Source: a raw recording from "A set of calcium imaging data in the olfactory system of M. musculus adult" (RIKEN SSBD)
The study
The authors use in vivo two-photon GCaMP imaging of sensory neurons, their axon terminals in glomeruli, and mitral/tufted (M/T) cells to compare activity during nasal airflow and during odors at several dilutions. Narrow strips are scanned at about 28 Hz to follow single sniff cycles.

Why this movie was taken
It is one trial of a concentration series that also includes butyric acid 1:300, 'Hex' (hexanoic acid or hexanal) 1:100 and 1:300, and a no-odor blank. Here the odor is butyric acid 1:8100 (inferred from the file label). The mouse is living and tracheotomized, with artificial sniffing, one cycle per 0.6 s (inferred). GCaMP3 (brighter when calcium rises) is in M/T cells, probably dendrites in glomeruli (inferred). Both panels show the same 509 x 24 µm strip, 0.66 µm per pixel. Top: gray fluorescence. Bottom: dF/F against the mean of 48-53 s, 4 µm blur; black no change, red +30%, yellow +80%, white +150% or more, blue -25%, cyan -50%. 207 frames, 0.106 s apart, each the mean of 3 scans, cover 48.0-69.8 s of a 73 s recording. Stimulus and breathing times are not recorded; odor onset is inferred at about 55 s from other trials. No motion or bleaching correction, so some apparent changes may be drift or noise.

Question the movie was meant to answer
Does fluorescence in the strip change around the time of this odor dilution, and if so where, when and in which direction?

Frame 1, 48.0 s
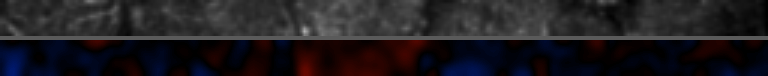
Mitral and tufted cells, the output neurons of the olfactory bulb, are at rest before the odor, yet their calcium is not uniform. Each principal M/T cell typically sends its apical dendrite into one glomerulus, where axons of sensory neurons sharing an odorant receptor release glutamate onto it. Periglomerular and other interneurons shape that drive, and firing opens calcium channels, so GCaMP3 brightens. The resting strip shows fine, textured neuropil in patches separated by darker gaps, probably glomeruli with intervening boundaries or vessels.

In other work, many sensory neurons also respond to the mechanical force of airflow, so artificial sniffing alone can drive the bulb rhythmically. The experiment asks whether very dilute butyric acid adds to, or suppresses, that airflow-driven activity, and in which glomeruli.

Now, about 7 s before the inferred onset, one central patch roughly 90 µm wide, a plausible glomerular size, sits modestly above its own 48-53 s mean, while its neighbors are near or slightly below theirs. Because the rise fills the patch and stops near its dark borders, its dendrites may share a sniff-driven or spontaneous calcium rise. A single frame cannot separate this from slow drift; repetition every 0.6 s would favor sniffing.

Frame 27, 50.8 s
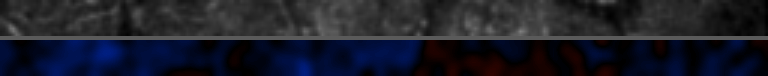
M/T dendrites in different glomeruli are rising and falling on their own schedules before odor, at the pace of the artificial sniff. The central patch's elevation is gone within 0.3 s, then returns every 0.6 s, at 48.6, 49.2, 49.8 and 50.4 s. Its neighbor across the dark gap peaks between those times, at 48.4 and 49.0 s and again, weakly, now. The fiber-rich patch at one end peaks near 49.4 s, about 0.1 s after the central one. Each swing is only about 3-7% above baseline, yet each patch keeps its own phase from cycle to cycle.

In other work, receptor terminals, tufted cells and mitral cells lock to the sniff, with mitral and tufted cells differing in phase (PMC7378796), which probably reflects when receptor input arrives and how local inhibition shapes it. Slow drift cannot explain a steady 0.6 s cycle with different phases side by side, and whole-strip motion fits poorly for the same reason. The present dip across the central patch, the fiber-rich end patch and the tissue between them is thus a trough, not suppression, and sets the range an odor response must exceed.

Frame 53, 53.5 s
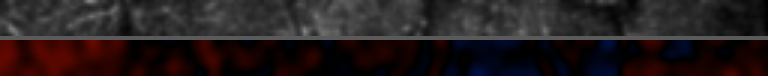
M/T dendrites still follow airflow before the odor, most clearly in the fiber-rich patch at one end of the strip, about 80 µm wide up to its dark border. Its calcium peaks about every 0.6 s (51.2, 51.7, 52.3, 53.0 and 53.5 s) with dips between, so several highs in a row need not mean sustained activation. A slower change rides on top: peaks of about +6% before 52 s reach +11-15% at 52.3-53.0 s, then slip back to about +8% now. This could be a spontaneous drift in resting drive. The no-odor trial shows the same patch wandering by more than 10% on its own.

The central patch peaks near 52.2 s, before the end patch does, and is down at 52.6 s. The patch across the dark gap beyond it keeps its own later phase, high near 52.0 s and low at 51.2 s.

This supports patch-specific sniff phases, probably set by input timing and local inhibition. Sideways motion of the strip is a fraction of a micrometer, so it is unlikely to create these separate rhythms, though small focus shifts could still contribute. No odor effect is evident yet.

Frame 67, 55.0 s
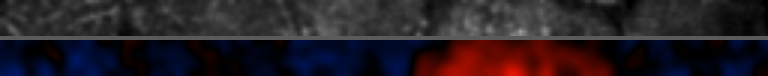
M/T dendrites in the patch across the dark gap from the central one have now had a sharp calcium rise, the first change to exceed the earlier flicker. At 54.8 s this patch was at baseline; by 55.0 s nearly all its roughly 130 µm width is raised, by about 15% on average across its core and up to about 25% in the strongest spots. The same spots of neuropil simply brighten in place, which argues against motion. The fit to the patch's borders suggests a burst of receptor-axon glutamate release driving dendrites of one glomerulus, or perhaps two adjoining ones.

The timing matches inferred odor onset, so butyric acid is a plausible cause, and the no-odor trial of the same strip shows no such rise. The patch's own sniff peaks, as at 53.8 and 54.5 s, reach no more than about 7% and fall at nearly this phase, so odor may have arrived with the same inhalation that normally drives it. The mild dips elsewhere match earlier sniff troughs and do not yet show lateral inhibition.

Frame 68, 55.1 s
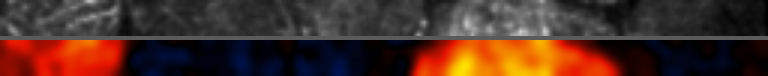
M/T dendrites in a second, separate glomerular patch have now joined the response. The fiber-rich end patch was near or slightly below baseline at 55.0 s; one frame later it is up about 20-40%, out to its dark border. The first patch has climbed further, from about +15% to +45-65% through its core, with a weaker flank away from the central patch. GCaMP3 reports calcium with a lag, so both may still be rising.

The patches between them stay near or slightly below baseline, so the drive is selective, as expected if only some receptor types bind butyric acid. The end patch's delay of about 0.1 s may reflect weaker or later receptor input. In the trial with butyric acid at 1:300 this same patch rises about one frame earlier, which fits a latency that shortens with concentration. It was low at 52.1 s, five inferred cycles earlier, so this is not its usual sniff peak simply amplified. The fibers keep their places, so motion cannot explain both rises. Odor is now the likelier cause.

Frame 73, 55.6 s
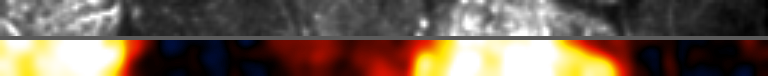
M/T dendrites in the two responding patches are now under strong, sustained drive, most likely from receptor axons sensitive to butyric acid even at this dilution. Calcium climbs fastest from 55.1 to 55.2 s, when the end patch goes from about +30% to +90% and draws level with the core of the first. Both then rise more slowly, reaching roughly +150% or more in places by 55.6 s. Little inhaled-odor rhythm shows over nearly one inferred cycle, probably because GCaMP3 decays slowly and input is still adding up.

The end patch's steeper climb weakens my suggestion that its delay meant weaker input; later arrival fits better. Its fibers and the first patch's spots brighten in place, so a focus shift cannot explain most of this.

The central patch began to rise at 55.2 s, after both responders, and is now up about 7-18% across its whole width, only slightly more beside the active border. Scattered or out-of-focus light, sniff drive or weak odor input could each contribute. The far-end patch stays near baseline, without a clear drop in its mean.

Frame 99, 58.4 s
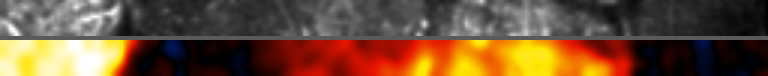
M/T dendrites in the two responding glomerular patches now diverge: the first is losing drive while the end patch holds. The first patch falls from about +140-150% in its core at 55.6 s to near +90% by 57.0 s, then more slowly to about +50-85%. The end patch keeps peaking near +130-140% on every 0.6 s cycle, and sniff rhythm has emerged on that plateau: it sinks to about +100% at 57.9 s, regains about +134% at 58.3 s and is falling again now. Bleaching or odor removal alone should not spare one patch, so receptor adaptation, or periglomerular inhibition of receptor terminals and M/T dendrites, is probably stronger in the first. In other mice, loss of glomerular output after prolonged odor was traced mainly to the receptor neurons (PMC4585128).

The central patch swings between about +16% and +30% each cycle, peaking at +33% at 58.2 s. It climbs while its bright neighbor dims, so scattered light cannot be the main cause. Its phase matches that before odor, suggesting weak odor input riding on airflow drive. The far-end patch stays at baseline and its small sniff rhythm has nearly vanished, as it does in the other odor trials, a hint that airflow-driven activity is held down there.

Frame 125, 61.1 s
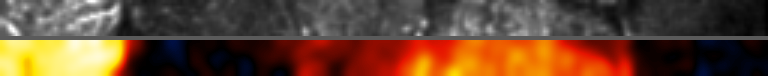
M/T dendrites in the first patch keep losing drive, while the end patch stays near its plateau with a strong airflow rhythm on top. The first patch slips from about +50-85% to +45-60%, a slow sag consistent with the receptor adaptation or terminal inhibition proposed earlier. The end patch swings between about +90-100% and +125-130% each cycle, so the odor is probably still present.

The central and end patches both peak at 58.8 s and dip at 59.7 s, when the first patch does not. On the inferred 0.6 s cycle, the central patch repeats its earlier highs and lows. A shared loss of focus fits poorly with the first patch holding; patch-specific sniff phases fit better.

The central response is also weakening: its peaks fall from about +33% at 58.2 s to +24% at 60.0 s and +18% now, and at nearly matched phases it falls from about +24% at 58.4 s to +16% at 60.2 s. The mean level of the other patches stays at baseline, and the far-end patch still shows almost none of the sniff rhythm it had before odor.

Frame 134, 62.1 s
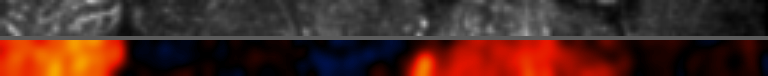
M/T dendrites in the end patch have now lost the drive that held them near plateau, most likely because the odor has stopped. Their calcium peaks at about +110% at 61.1 s, falls through +55% by 61.6 s to about +30% at 61.9 s, then recovers to near +50%. The fibers dim in place, so this is probably a drop in receptor input followed by calcium clearance and GCaMP3 decay. In the other odor trials of this series the responding patches begin falling at this same moment, and the blank shows no such fall, so odor offset about 6 s after onset fits better than adaptation or late inhibition of one glomerulus.

The first patch falls too, but then cycles: about +53% at 61.1 s, +29% at 61.4 s, +52% at 61.8 s and +26% now. Its sniff-paced swing has grown from a few percent to some 25%, so airflow paces it far more strongly than during the odor. Residual odor or altered responsiveness to airflow could each do this.

The central patch, +18% at 61.1 s, is near zero now, so its weak response ends with the others. The patch beside the end one blips up about 8% at 61.3 s and the far-end patch about 6% at 61.8 s. Both are brief so far.

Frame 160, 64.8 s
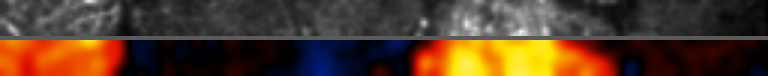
M/T dendrites in the first patch regain drive after the odor's likely end, and their airflow rhythm becomes dominant. Sniff by sniff, its troughs rise from about +26% at 62.1 s to +38% at 63.9 s and its peaks from about +57% at 62.4 s to +77% now, so sniff phase alone cannot explain the recovery. Each cycle swings by some 30%, several times its swing before odor, and peaks about 0.2 s later in the cycle than it used to. The end patch rebuilds from about +30% to +72% by 63.4 s, then declines, and is near +45% in a sniff trough now.

Odor offset alone predicts a simple decay, so something restores activity. Uneven residual odor, relief of terminal inhibition or a delayed off-response could each contribute; without a stimulus record these cannot be separated.

The far-end patch joins late: its mean rises about 6% from 62.2 to 63.8 s and its sniff rhythm returns. The same happens after the other odors, so it probably is a rebound as odor-evoked inhibition lifts. Off-responses are known in juxtaglomerular neurons (PMC3578271).

The central patch has sunk about 5-10% below baseline and its rhythm has shrunk to about half, while the patch next to it stays near baseline. Reduced rhythm with reduced level favors weak inhibition over focus drift.

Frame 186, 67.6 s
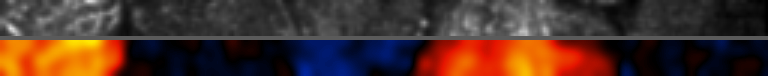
M/T dendrites in the two responding patches now alternate on the inferred 0.6 s sniff cycle, so both remain under airflow-paced drive about 6 s after the odor's likely end. The first patch is high (about +75% on average) at 64.8, 66.6 and 67.2 s, whole numbers of cycles apart, when the end patch is near its low (about +35-45%). At 65.2, 65.8 and 67.6 s the end patch rises to about +55-60% while the first sinks to +43-50%. This near-antiphase probably reflects different input latencies and local inhibition; direct inhibition between the patches is not shown.

Much of the contrast between them at any one moment is therefore sniff phase. At matched phase the first patch's trough is unchanged, about +44% at 65.2 s and +43% at 67.6 s, so its drive has reached a steady level. The end patch's cycle average instead slips from about +55% to below +50%.

The central patch stays about 5-10% below baseline at every phase, with less than half its earlier rhythm, while its neighbor near the end patch keeps both its level and its rhythm. The same loss follows both 'Hex' trials but not the blank, which makes weak sustained inhibition or adaptation of airflow drive more plausible than focus drift.

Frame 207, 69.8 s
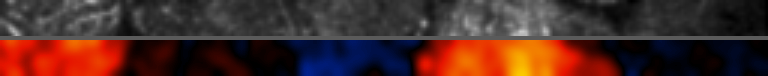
M/T dendrites in the two responding patches keep a repeating airflow-paced rhythm, with calcium still well above rest about 8 s after the odor's likely end. The first patch reaches about +70-75% at 67.9 and 69.1 s, two inferred cycles apart, and falls to about +42% at 67.6 and 69.4 s, three apart. The end patch peaks when the first is low and is lowest, near +28%, at 69.1 s; its average is still slipping slowly.

The first patch's swing is about five times what airflow drove before odor, and peaks about 0.2 s later in the cycle, while the central patch and its neighbor near the end patch keep their old timing. Lingering odor with partly adapted receptors could sustain this, but lasting potentiation of airflow-driven input is also possible.

The central patch remains about 5-10% below baseline with a reduced rhythm, consistent with weak inhibition or adaptation. Around the inferred onset, then, two patches responded strongly and one weakly until odor offset. The blank trial of the same strip shows none of these steps, only sniff rhythm and slow wandering, which supports odor as the cause. Recovery to baseline is not captured.

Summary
Mitral/tufted (M/T) dendrites collect glutamate from receptor axons within single glomeruli, while local interneurons shape that drive; firing raises calcium and GCaMP3 brightens. Before odor (48.0-54.8 s), patches swung by a few percent every 0.6 s, each at its own phase of the artificial sniff. At 55.0 s the first patch, across the dark gap from the central one, rose by about 15%; by 55.1 s the fiber-rich end patch had joined. Both reached roughly +150% in places by 55.6 s. The first then sagged to about +50-85% by 58.4 s and +45-60% by 61.1 s, as adaptation or inhibition of receptor terminals might cause, while the end patch held a plateau of about +90-140% with strong sniff rhythm. The central patch reached +33% at 58.2 s. From about 61.2 s all three fell together, probably at odor offset: the end patch dropped to about +30% by 61.9 s and the central patch to zero by 62.1 s, then to 5-10% below baseline. The far-end patch, almost without rhythm during odor, rose about 6% at 62.2-63.8 s. The first patch partly recovered by 64.8 s. Thereafter both strong responders alternated on the sniff cycle, still well above rest at 69.8 s.

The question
Largely answered. Fluorescence clearly changes around the inferred onset: it rises in the first patch at 55.0 s and the end patch at 55.1 s, strongly in both, and weakly in the central patch from 55.2 s. These rises exceed earlier flicker, fit patch borders and brighten structures in place; sideways motion stays well under a micrometer. In the blank trial no patch steps by more than about 2% at this time, which supports odor as the cause, although single trials without a stimulus record cannot prove it. The patch beside the end one shows no sustained change. The far-end patch keeps its level during odor but loses its sniff rhythm, and rises slightly afterwards. A lasting decrease appears only in the central patch, after the odor; it also follows both 'Hex' trials, but its cause is not separated. Recovery is not captured.

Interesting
1. The two responders differ in time course. The end patch starts about 0.1 s later and holds its plateau; the first sags by more than half. With butyric acid at 1:300, the end patch starts earlier, the central patch and its neighbor near the end patch are recruited, and the first patch rises only about 30% and fades. Stronger lateral or terminal inhibition of the first patch could explain this, as could its receptors adapting at higher concentration. The difference is clear; its cause is a guess. Imaging receptor terminals and M/T dendrites together, with GABA-B blockade, could test it.

2. After the odor, both responders stay elevated and alternate in near-antiphase. The first patch's sniff-paced swing is about five times larger than before odor, and in both patches its peak falls about 0.2 s later in the cycle, while the central patch and its neighbor near the end patch keep their timing. Lingering odor could do this, or odor may have altered airflow-driven input. I am confident of the change in rhythm, unsure why it persists. Odor-sensor and airflow recordings, longer trials and changed sniff rates would help.

3. The central patch responds weakly, then sits below baseline with less than half its sniff rhythm, while the blank keeps its rhythm. Delayed lateral inhibition or adaptation of airflow drive would lower both level and rhythm; focus drift explains this less well. Confidence is moderate that the loss is real, low about its cause. Repeats with a calcium-independent marker, then local GABA blockade, could test it.

